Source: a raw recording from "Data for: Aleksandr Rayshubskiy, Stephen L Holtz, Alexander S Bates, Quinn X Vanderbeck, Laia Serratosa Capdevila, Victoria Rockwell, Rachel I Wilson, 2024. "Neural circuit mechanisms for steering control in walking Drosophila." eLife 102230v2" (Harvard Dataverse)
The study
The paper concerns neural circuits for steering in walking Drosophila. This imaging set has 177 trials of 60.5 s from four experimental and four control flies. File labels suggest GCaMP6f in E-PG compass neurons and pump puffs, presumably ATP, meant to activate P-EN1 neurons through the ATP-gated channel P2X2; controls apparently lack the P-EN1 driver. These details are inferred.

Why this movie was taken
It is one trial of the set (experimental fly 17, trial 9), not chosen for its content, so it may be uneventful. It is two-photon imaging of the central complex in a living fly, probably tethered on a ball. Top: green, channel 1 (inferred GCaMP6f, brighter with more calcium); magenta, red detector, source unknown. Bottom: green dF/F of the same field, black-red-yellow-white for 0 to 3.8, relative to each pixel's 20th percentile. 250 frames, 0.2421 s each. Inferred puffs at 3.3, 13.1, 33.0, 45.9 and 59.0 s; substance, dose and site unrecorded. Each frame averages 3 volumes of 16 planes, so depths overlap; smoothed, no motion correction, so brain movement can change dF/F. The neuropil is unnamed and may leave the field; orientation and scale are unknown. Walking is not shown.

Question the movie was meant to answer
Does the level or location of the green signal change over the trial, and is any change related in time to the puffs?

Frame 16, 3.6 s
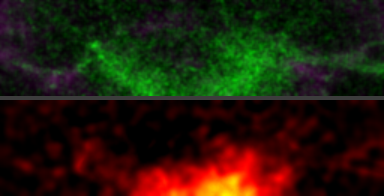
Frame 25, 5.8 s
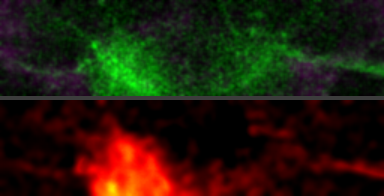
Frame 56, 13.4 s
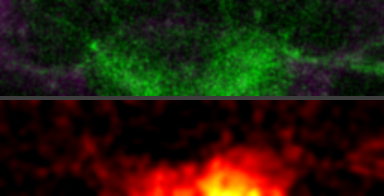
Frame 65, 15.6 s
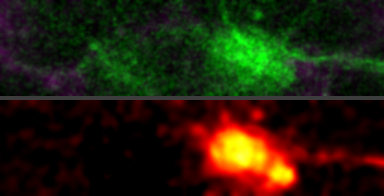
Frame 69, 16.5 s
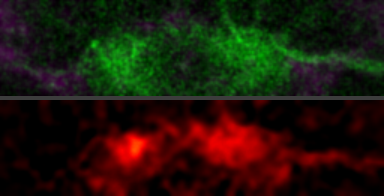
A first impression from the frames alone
All five puffs draw the bump to one visible site, but that site lies where the ring leaves the field. In the frames, a strong surge on the lower far flank follows every inferred puff within about 1 s (peaks near 13.6, 33.5, 46.7 and 60.0 s, and about 4 s), including puff 4 from near quiet. Established model: P-EN input to one side of the bridge normally shifts the bump by an offset, so the end point should follow the start. A common end point instead suggests that local stimulation pins the bump at the ring sector fed by the stimulated P-EN1 neurons. The caution is that the surge always touches the lower edge of the field, so different true peaks below the edge could look alike.

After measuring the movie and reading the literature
Each puff sends the compass signal to one spot
In two flies, all 16 puffs measured brought the brain's heading signal to about the same place on its ring within roughly a second; the authors already say in their Methods that this tended to happen and used it to time their puffs.

Tests that could not be made come first. The pipette was not moved, the protocerebral bridge is outside the movie and walking is not shown. So the claim that the bump is pinned at the sector fed by the stimulated P-EN1 cells is inferred, not seen.

The fly's compass is a ring of E-PG neurons with a bump of activity marking heading; P-EN1 neurons push it round as the fly turns. In this movie all five of five puffs were followed by a surge at one site. The signal peaks at -35 to -46 degrees in image angle, 0.8-1.2 s after the pulse. A fixed time after the puff gives the same answer, so choosing the peak did not create it. No site onset occurs without a puff. Brain movement is negligible and undivided green fluorescence agrees with dF/F.

The surge touches the lower edge, as the reader warned. Phase without the edge rows is equally tight, and fibres outside the ring show a similar pattern after all eleven puffs of two fly 17 trials. This makes widely different hidden peaks unlikely, but neighbouring wedges could not be told apart, and depth averaging may overlap them.

Does the end follow the start? This movie hardly tests it: four of five puffs began from the same side and the fifth from a dim bump. The experimenters timed puffs by hand for large jumps, so clustering is by design. Fly 19 is the better test. Two bright starts on the far side ended at -40 and -58 degrees, close to three others at -64 to -67 degrees, four frames after the puff, although they had not converged at two frames. A constant offset predicts otherwise. Fly 17 trial 8 agrees in six of six puffs, one from a different, dim start. In all, 16 of 16 puffs in two flies converge, but only two come from bright bumps far from the usual side. Fly 23 is weak and post hoc. The single control fly measured had a site onset after 2 of 8 puffs, nine onsets at other times, and no convergence.

None of this is new. The source paper's Methods say that the bump tended to jump to the same location in every trial, and that this guided puff timing. It credits Green et al. 2019 for the method and the jump; that paper could not be opened. What is left is a measurement of how tight the end point is in three movies of two flies. A hint that the end point depends slightly on the start weakened at fixed lag. The interest as a discovery is low.

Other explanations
1. Constant offset (pure rotation). For: most starts are clustered, giving shifts of 86-131 deg in 4 of 5 main puffs. Against: fly 19 shifts of 12 to 229 deg, and two dim-start puffs in fly 17. About 0.05.
2. Different peaks below the lower edge look alike. For: every main-movie surge touches the edge, and the fibre test does not resolve neighbouring wedges. Against: same fibre pattern, equally tight phase without edge rows. About 0.07 for differences larger than about one wedge.
3. Experimenter timing. Puffs were timed by hand for large jumps. Real, explains the clustered starts, and weakens fly 17 as a test.
4. Spontaneous turning through a favoured sector. The control visits a similar image angle often, including after 2 of 8 puffs, but without locking. About 0.03.
5. Movement or a direct ATP effect on E-PG cells. Shifts at most 0.3 px in the main movie and 0.6 px in trial 8; the one control fly measured does not follow. About 0.03.

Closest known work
Nearest and opened: PMC12279373, the source paper. Same: same experiment, the common end location stated in words. Left as new: only the numbers for these movies (SD 2-10 deg at fixed lag, the edge check).
PMC5440168 (opened, passages): P-EN cells integrate angular velocity; cites Green et al. 2017; no end-point test in the passages found.
PMC7419142 (opened, passages): models whole-hemisphere P-EN stimulation shifting the heading signal; differs from a local puff.
PMC9477501 (opened, passages): connectome of the P-EN/E-PG loop with shifted projections; anatomy, not this test.
PMC10881397 (opened, passages): ATP and P2X2 in PFL2 cells; different cells and question.
PMC10881393 (opened, passages): no P2X2 stimulation found.
Green et al. 2017 and 2019 not opened: the ids tried were guesses and not in the open collection. The source paper credits Green 2019 for the procedure and the jump.

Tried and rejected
Peak-picking as the cause: rejected, since fixed lags give the same end phase. Motion: rejected. dF/F scaling: rejected, since undivided green agrees; clipping of 15-37% of site pixels at the peak remains. Projection: each frame is the mean of 3 volumes of 16 planes, so wedges at different depths may overlap; the fibre check argues against widely separated wedges but not neighbours. Averaging over 0.24 s can blur a fast sweep into a jump but cannot make puff locking or convergence over 1 s. Excerpting: only 6 of 177 trials were seen; flies 22, 02 and 04 were not available and control fly 03 was not opened.
Results against the reading: first fly 23 region gave no response, the second was chosen after viewing frames; puffs at 5.1 s and 60.0 s there were not scored separately, being merged with neighbours or at the end. Control site onsets after 2 of 8 puffs. Two fly 19 onsets outside the 1.5 s window. Fly 19 not converged at 2 frames (SD 62 deg).

